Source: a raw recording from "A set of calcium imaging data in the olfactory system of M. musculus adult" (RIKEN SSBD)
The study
In vivo two-photon GCaMP imaging of sensory neurons, their axon terminals in glomeruli, and mitral/tufted (M/T) cells. It compares activity during different nasal airflows and odor dilutions. A matching recording uses continuous airflow.

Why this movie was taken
One of many trials, not chosen for its content. It shows M/T cells of the olfactory bulb (dendrites in glomeruli, inferred) with amyl acetate 1:10000 and one artificial sniff per 0.6 s (inferred). Both panels show the same 509 x 24 µm strip, 0.66 µm per pixel. Top: GCaMP fluorescence in gray. Bottom: dF/F against the mean of 41-46 s; black no change, red +30%, yellow +80%, white +150% or more, blue -25%, cyan -50%. There are 188 frames, 0.106 s apart, each the mean of 3 scans, covering 41.0-60.8 s of a 315 s recording. Odor onset, the first of six, is inferred at about 48 s, some 7 s into the movie; its end is not recorded. Motion and bleaching are uncorrected, detector offset is not subtracted, and the map is blurred by 4 µm.

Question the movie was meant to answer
Does M/T fluorescence change with odor under periodic airflow, and if so where and when?

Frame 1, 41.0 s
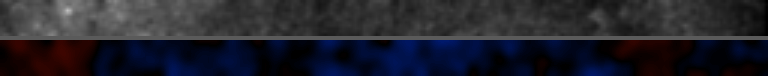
Mitral and tufted cells are the output neurons of the olfactory bulb, and this strip probably crosses their apical dendrites within several glomeruli. In the mouse, sensory axons carrying the same odorant receptor converge on a glomerulus and release glutamate onto these dendrites, while periglomerular and granule cells inhibit them. Firing and synaptic input let calcium in, and GCaMP reports it with a lag of tenths of a second. Sensory neurons also respond to airflow pressure itself, so periodic sniffs can pace M/T cells without odor. The experiment asks whether dilute amyl acetate, drawn in every 0.6 s, adds to or reshapes that activity, and in which glomeruli.

The odor is not due for about 7 s, so the cells are in their resting, air-driven state. GCaMP is brightest at one end of the strip, around a compact spot that could be a cell body or dense dendritic tuft; resting brightness mixes expression, depth and calcium. Dendrites at that end, and in a patch near the opposite end, sit modestly above their own pre-odor mean, while much of the middle sits slightly below. Neighbouring glomeruli may therefore be at different points of ongoing or sniff-linked activity, but noise or slight tissue motion could do the same in one frame.

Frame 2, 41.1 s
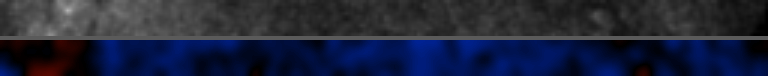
The M/T dendrites are still in their air-driven state, well before odor, and fluorescence has slipped slightly lower along most of the strip within a tenth of a second. The dendrites near the far end that stood above their own mean have fallen to or below it, leaving only a small spot, and the raised patch around the bright spot at the opposite end has shrunk but persists.

A dip shared by so many dendrites suggests a common cause rather than inhibition of one glomerulus. It could be the falling phase of a sniff-paced calcium signal, as GCaMP loses calcium between air pulses, but a small shift in focus with breathing or pulse would dim the strip in the same way. The change is close to frame-to-frame flicker, so only recurrence every 0.6 s would support sniff pacing. The far patch's quick loss weakens the idea that it marked a distinctly active glomerulus.

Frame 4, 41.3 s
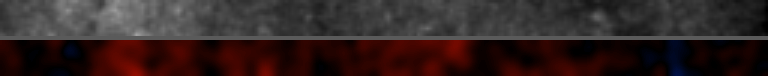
The M/T dendrites swing from below to above their pre-odor mean within about 0.2 s, probably on the rising phase of an air-driven calcium signal. GCaMP rises first in the middle of the strip, then across most of it, including dendrites beside the compact bright spot. The change is ordered and broad, with a local swing of roughly 20-25%, so the earlier dip now looks less like simple flicker.

If an air pulse is the cause, it would excite sensory axons across many glomeruli, and their glutamate would depolarize the M/T dendrites together; a rise this fast is plausible for GCaMP. Dendrites around the bright spot instead fall back toward their mean, and a narrow band near the far end stays low, so not every glomerulus would share the same phase. However, the bright spot fades as neighbouring structures brighten, which a breathing-linked focus shift could also produce. One rise cannot establish a 0.6 s rhythm, and odor is still not due.

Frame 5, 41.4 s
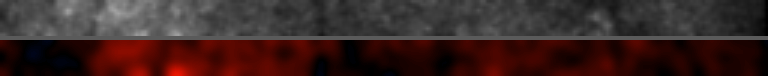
The M/T dendrites, still without odor, hold most of their broad rise for a second frame, so this looks more like a shared state than one-frame flicker. GCaMP is highest in the dendrites beside the compact bright spot, about 14% up with one small focus just reaching +30%, while the tissue around the spot itself stays near its mean.

The middle of the strip, where the rise began, has already slipped from about +6% to +3%. The low band near the far end has disappeared, which argues against sustained inhibition of that glomerulus. Glomeruli peaking at slightly different times after one air pulse could produce this pattern, since sensory input and local inhibition differ between them. So small a drop needs no tissue movement to explain it: a fast GCaMP decays in about 0.15 s (GCaMP6f in mouse cortex, PMC7378796), although the variant here is unknown and a 3% change is close to noise. A repeat near 41.9 s would favor sniff pacing, although rhythmic motion could also recur.

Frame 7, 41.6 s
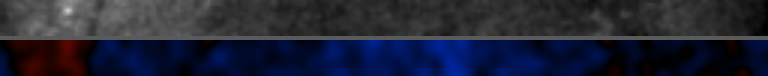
The M/T dendrites, still without odor, have swung from above to below their pre-odor mean in about 0.2 s. GCaMP fell first in the middle of the strip, then in its flanks, and is now lowest at the middle's border toward the far end, about 15% down; the far end is close to its mean. The middle also led the rise, so its dendrites may run slightly ahead in a shared air-driven cycle. Between air pulses, calcium is cleared as sensory glutamate release wanes, and periglomerular inhibition may hasten the fall.

The dendrites around the compact bright spot do not join the fall. They stay within about 5% of their mean, ending slightly above it, while those beside them drop by almost 20%. Air may drive that glomerulus weakly or with a different timing, and one cycle cannot tell these apart. The fall elsewhere is not too fast for a GCaMP that decays in about 0.15 s (GCaMP6f, PMC7378796). However, the spot becomes sharper as the rest dims, so a rhythmic focus shift remains possible.

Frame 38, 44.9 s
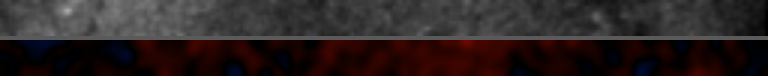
The M/T dendrites are still in their pre-odor, air-driven state about 3 s later, and the rhythm persists. GCaMP peaks along most of the strip near 44.3-44.4 s, falls to a trough near 44.7 s and is climbing again by 44.9 s. The cycle lasts 0.60 s, averages about 12-17% from peak to trough and matches the sniff interval. A matching recording of this strip under continuous airflow lacks it, so pulsed air probably drives it through sensory axons. In other mice, GCaMP6f signals lock to sniffs without odor in most tufted cells but few mitral cells (PMC7378796), so tufted dendrites may carry much of it.

The middle again leads, rising at 44.8 s while far-end dendrites remain low until about 0.1 s later; the far end has lagged by about that much in every cycle so far, so input or inhibition probably reaches it later.

Dendrites around the bright spot show no steady 0.6 s rhythm, so their apparent opposite phase was probably independent activity. The spot fades near this peak and sharpens near the trough, but does not do so on a regular sniff cycle, which weakens rhythmic tissue motion as the cause.

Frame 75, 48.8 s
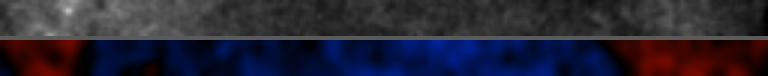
The M/T dendrites are probably in their first sniffs of odor, if onset was near 48 s, but the air-driven rhythm still dominates. Over the last cycle, GCaMP goes from a broad trough at 48.2-48.3 s to a peak at 48.4-48.5 s and back to a trough across the middle by 48.8 s.

The dendrites just beside the compact bright spot rise most, by about 19% overall and to roughly +37% at one focus. Dilute amyl acetate could be adding sensory glutamate in that glomerulus. However, the same focus was equally high at 47.9 s, at about the inferred onset, and the signal falls below its mean by 48.8 s, so these larger peaks are not yet an odor response. Spontaneous activity could produce them: without odor or air pulses, these dendrites rise as much in the continuous-airflow recording.

Far-end dendrites start low at 48.4 s, rise 0.1-0.2 s after the rest and remain raised now, strengthening the evidence for staggered timing between glomeruli. The bright spot was sharp at the 47.9 s peak and fades only briefly near 48.5 s, so a focus shift tied to each sniff fits poorly.

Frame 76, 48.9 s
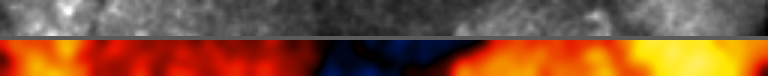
The M/T cells now break from the air-driven pattern, in what is probably their first clear odor response. Within 0.1 s, GCaMP in the far-end dendrites climbs to roughly +80-90%, and dendrites flanking them and around the compact bright spot reach about +40-60%, above the earlier rhythmic peaks. Amyl acetate probably adds synchronized glutamate release from tuned sensory axons to the next air pulse, driving a burst of M/T firing and dendritic calcium entry.

The middle, which usually led each cycle, stays at or slightly below its mean, with a sharp edge against the rising dendrites. Its glomeruli may lack receptors sensitive to this dilution, or be held down by lateral inhibition; a slightly low signal cannot separate these. The bright spot stays sharp while its surroundings brighten, so the focus shift suspected earlier explains this rise poorly. The far end's raised signal at 48.8 s may have been the response beginning. Whether it persists or follows later sniffs remains to be seen.

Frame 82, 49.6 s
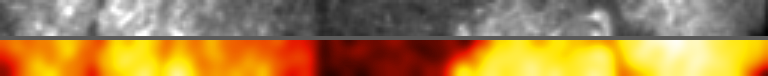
The M/T dendrites complete one large odor-driven cycle and begin a second, so the response may be following the sniff rhythm. GCaMP surges at 49.0-49.1 s and peaks at 49.1-49.2 s, at about +90-125% averaged over the dendrites on both sides of the middle. It falls to a trough at 49.5 s and climbs again by 49.6 s, about 0.6 s after the first rise. Each odor-laden air pulse probably triggers a glutamate volley from tuned sensory axons. The trough stays well above the pre-odor mean, so calcium, or slowly decaying GCaMP, carries over between sniffs.

Timing differs between neighbours: dendrites around the bright spot fall by 49.3 s, while those just beside them hold their peak until then. The far end now peaks first, about 0.15 s before its air-driven rhythm would have brought it. It also keeps the most signal in the trough and leads the new rise, perhaps because its odor input is stronger or arrives earlier.

The middle stays near +10-15% and loses its usual dip below baseline, behind a fixed border that may separate glomeruli. Light scattered from its neighbours could produce this and could also hide some suppression.

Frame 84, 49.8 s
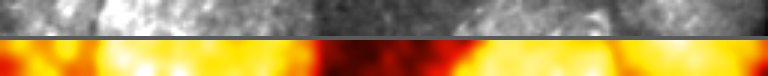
The M/T dendrites reach their second odor-driven peak, 0.5-0.6 s after the first. In most responsive dendrites it is within about 10% of the first peak, but around the bright spot it is a quarter smaller. Because each rise starts from a raised trough, the added signal is roughly half or less of the first. Receptor adaptation, presynaptic inhibition or GCaMP nearing saturation could each explain that.

The glomeruli also keep their order. Far-end dendrites, already high at 49.6 s, begin to fade by 49.8 s. Those beside the compact bright spot jump from about +50-75% to +85-115% within 0.1 s and hold, while those around the spot rise with them but are already falling by 49.8 s. This probably reflects differences in sensory input strength or latency and in how quickly periglomerular inhibition cuts off each burst, although carry-over could also make the far end seem earlier.

The spacing fits one volley per air pulse. However, the matching continuous-airflow recording also gives two odor peaks about 0.55 s apart, so pulsed odor delivery or circuit dynamics could space them too.

The middle remains near +10-15% beside neighbours at +100%, and its borders do not move, so tissue motion explains little. Its glomerulus is probably weakly tuned to this dilution.

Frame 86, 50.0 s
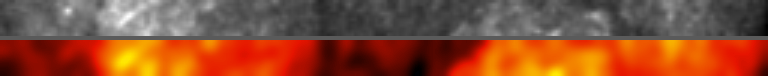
The M/T dendrites leave their second odor-driven peak together, probably because sensory glutamate release wanes between air pulses while calcium is cleared and local inhibition shortens firing. In about 0.2 s, GCaMP drops from roughly +100% to +35-60% in most responsive dendrites. They remain above their pre-odor mean, so carry-over between sniffs continues.

The order repeats the first cycle: dendrites around the compact bright spot, already falling, drop to about +17%, while those just beside them keep foci near +80%. That neighbouring region also splits, its half toward the middle weaker and fading sooner, so it may contain two glomeruli or differently driven dendrites. The far end holds less than the dendrites beside the spot, as it did at 49.4 s in the first fall, because it peaks earlier.

Around the spot the signal falls with a time constant near 0.15 s, about the decay of GCaMP6f itself (mouse cortex, PMC7378796). A focus change is therefore not needed; calcium entry there probably stops abruptly. The middle stays about 10% above its mean, so it barely shares the odor cycle.

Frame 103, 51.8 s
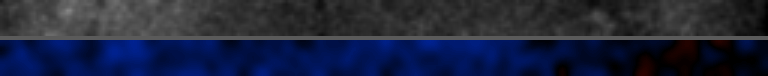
The M/T cells have left the odor-driven state and returned to a weak air-driven rhythm. The strong signal is gone by about 50.4 s on the bright-spot side and by 50.6 s at the far end, where the fall pauses near +30% at 50.1-50.3 s, perhaps a weak third sniff response. The odor pulse has probably stopped, though adaptation of the sensory axons or recruited inhibition could also have ended the response.

The latest cycle runs from a trough at 51.2-51.3 s to another at 51.8 s. GCaMP rises beside the compact bright spot and in the middle at 51.4-51.5 s, and peaks only at 51.7-51.8 s toward the far end, restoring the pre-odor order. The far end's lead in the odor response was therefore probably tied to odor input.

The middle reaches about +7%, so its circuit follows airflow despite its weak odor signal. Dendrites around the spot sink to about -10 to -12% at 50.6-51.1 s and stay below their mean. In the continuous-airflow recording the same dendrites responded about four times less and show no such dip, so after-inhibition or lowered excitability after strong firing fits better than bleaching.

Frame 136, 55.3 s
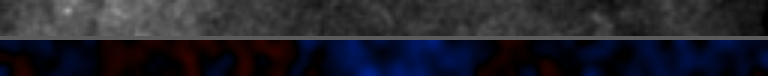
The M/T dendrites remain in the weak air-driven rhythm more than 4 s after the last strong odor cycle, with no sign of renewed or lingering odor drive. From a shared trough at 54.9 s, GCaMP beside the compact bright spot jumps within 0.1 s to about 10% above its mean, with foci near +20%; dendrites between the middle and the far end follow at 55.1 s, and both fade by 55.3 s. These swings match the pre-odor range, so the circuit probably recovered without a lasting gain change.

Dendrites around the spot are already low at 54.9 s and stay 6-9% down until 55.2 s while their neighbours rise across a sharp border, then return near their mean by 55.3 s. That recovery argues against bleaching as the cause of their low signal. Since the odor response they have shown no steady 0.6 s rhythm, and the spot dims and sharpens with its own surroundings rather than with each sniff, so this glomerulus probably has independent ongoing activity or inhibition.

The middle does not lead here, and the far end, raised at 54.7 s, is slightly low at 55.3 s, so the timing order between glomeruli in plain airflow is less fixed than earlier notes implied.

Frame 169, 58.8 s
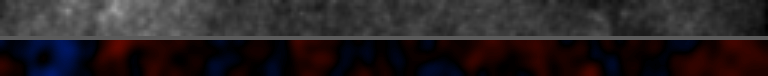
The M/T dendrites are still in the air-driven rhythm, about 8 s after the strong odor response ended, with no rebound and no lasting gain change. After a broad peak at 58.2 s, GCaMP falls to a trough at 58.5 s, about 12-13% down in the middle and in the dendrites next to it toward the far end, and then recovers, again about 0.6 s per cycle.

Dendrites just beside the compact bright spot rise first, to about +6% with a focus near +20% at 58.6 s, and the middle and far end follow over the next 0.1-0.2 s. They also led at 54.9 s, but across the cycles so far they and the middle rise together on average, within about 0.03 s. Only the far end is reliably late, by about 0.07-0.09 s, so sensory input probably reaches it later or inhibition holds it back.

Dendrites around the spot stay slightly below their mean throughout. The spot is clear near this peak and dim in the trough, opposite to 44.4-44.7 s, which weakens the idea of a fixed sniff-locked focus shift.

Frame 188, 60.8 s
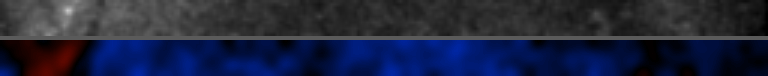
The M/T dendrites end the movie in the same weak air-driven rhythm, with no renewed odor drive. From a broad trough at 60.2-60.3 s, GCaMP jumps in 0.1 s to near its pre-odor mean, peaks slightly above it in and next to the middle at 60.5 s, then at the far end, at about +8%, at 60.6 s. Most of the strip is about 10% down again by 60.8 s, while the late far end is only just below its mean, so air pulses probably still pace sensory input.

The far end lags again, its most repeatable feature, but dendrites beside the compact bright spot barely rise, so the size and order of their response vary between cycles. Around the spot, dendrites sit about 4% above their mean, with foci near +12%, as the rest troughs, so their earlier low signal was not simple bleaching. The spot stays sharp throughout, so a focus shift alone explains this cycle poorly.

In this trial, the probable odor response was a transient increase with two peaks about one sniff apart on both sides of a largely unresponsive middle; replication would need the later odor pulses.

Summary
Mitral and tufted cells probably receive glutamate from sensory axons in each glomerulus, while local inhibition shapes their output; GCaMP reports the resulting dendritic calcium. From 41.0 s, before odor, fluorescence in most of the strip rose and fell by about 11-17% on average every 0.60 s, matching the sniff interval, with the far end about 0.1 s late. Air pressure on sensory neurons probably paced it, because the matching continuous-airflow recording lacks this rhythm. Dendrites around the compact bright spot followed it weakly or not at all.

Beside the spot, two somewhat larger peaks came near 47.9 and 48.5 s. At 48.9 s the dendrites on both sides of a quiet middle rose sharply, first and most strongly at the far end. Two large cycles followed, peaking at 49.1-49.2 and 49.6-49.8 s at about +80-125%, with troughs still above baseline. The strong signal was gone by about 50.4 s on the spot side and 50.6 s at the far end, after a brief pause in its fall there. The dendrites around the spot then dipped about 10% below baseline for roughly a second. The weak rhythm continued until 60.8 s, with no second odor response or lasting gain change.

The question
Partly answered. Fluorescence clearly rose soon after the inferred odor onset, from 48.9 s to about 50.4 s, on both sides of the middle. The 48.9 s frame and the kymograph show it best, against the weak cycles at 41.0-41.6, 51.8 and 60.8 s. The rise is several times the air-driven rhythm, and fixed borders between responding and quiet tissue argue against motion as its main cause. The continuous-airflow recording responds at the same time and in the same order, most similarly toward the far end, but reaches only about +25-45% on the spot side, against +90-125% here. It too has two peaks about 0.55 s apart, so the air pulses need not have set that spacing. However, each condition is one odor pulse with inferred timing, the periodic condition rests on the caption, and there is no blank trial, so odor remains the probable rather than proven cause.

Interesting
1. The middle followed air but stayed within about 15% of baseline during odor, in both airflow conditions. Its glomerulus may be mechanically driven yet insensitive to this dilution, or inhibition may cancel odor input. I am fairly sure of the pattern, not the cause, and light scattered from its neighbours may hide suppression. Raising concentration, imaging sensory terminals and blocking inhibition locally would separate these.

2. The far end lagged in nearly every air cycle but led both odor rises, peaking 0.15-0.2 s ahead of its air-driven phase; it also led in continuous airflow. Odor may shorten its latency through stronger tuned input, giving a timing cue for identity. Confidence is moderate, with two odor cycles per trial. Faster line scans aligned to sniffs across all six pulses would test it.

3. Around the bright spot, dendrites ignored most air pulses yet responded strongly to odor drawn in by them, about four times more than under continuous airflow, and then dipped below baseline. Pulsed flow may synchronize their odor input, and strong firing may recruit after-inhibition, but trial-to-trial differences in odor delivery could explain both. Confidence is low with one trial each. Repeating both airflows while recording odor concentration with sensory-terminal and M/T calcium would test this.

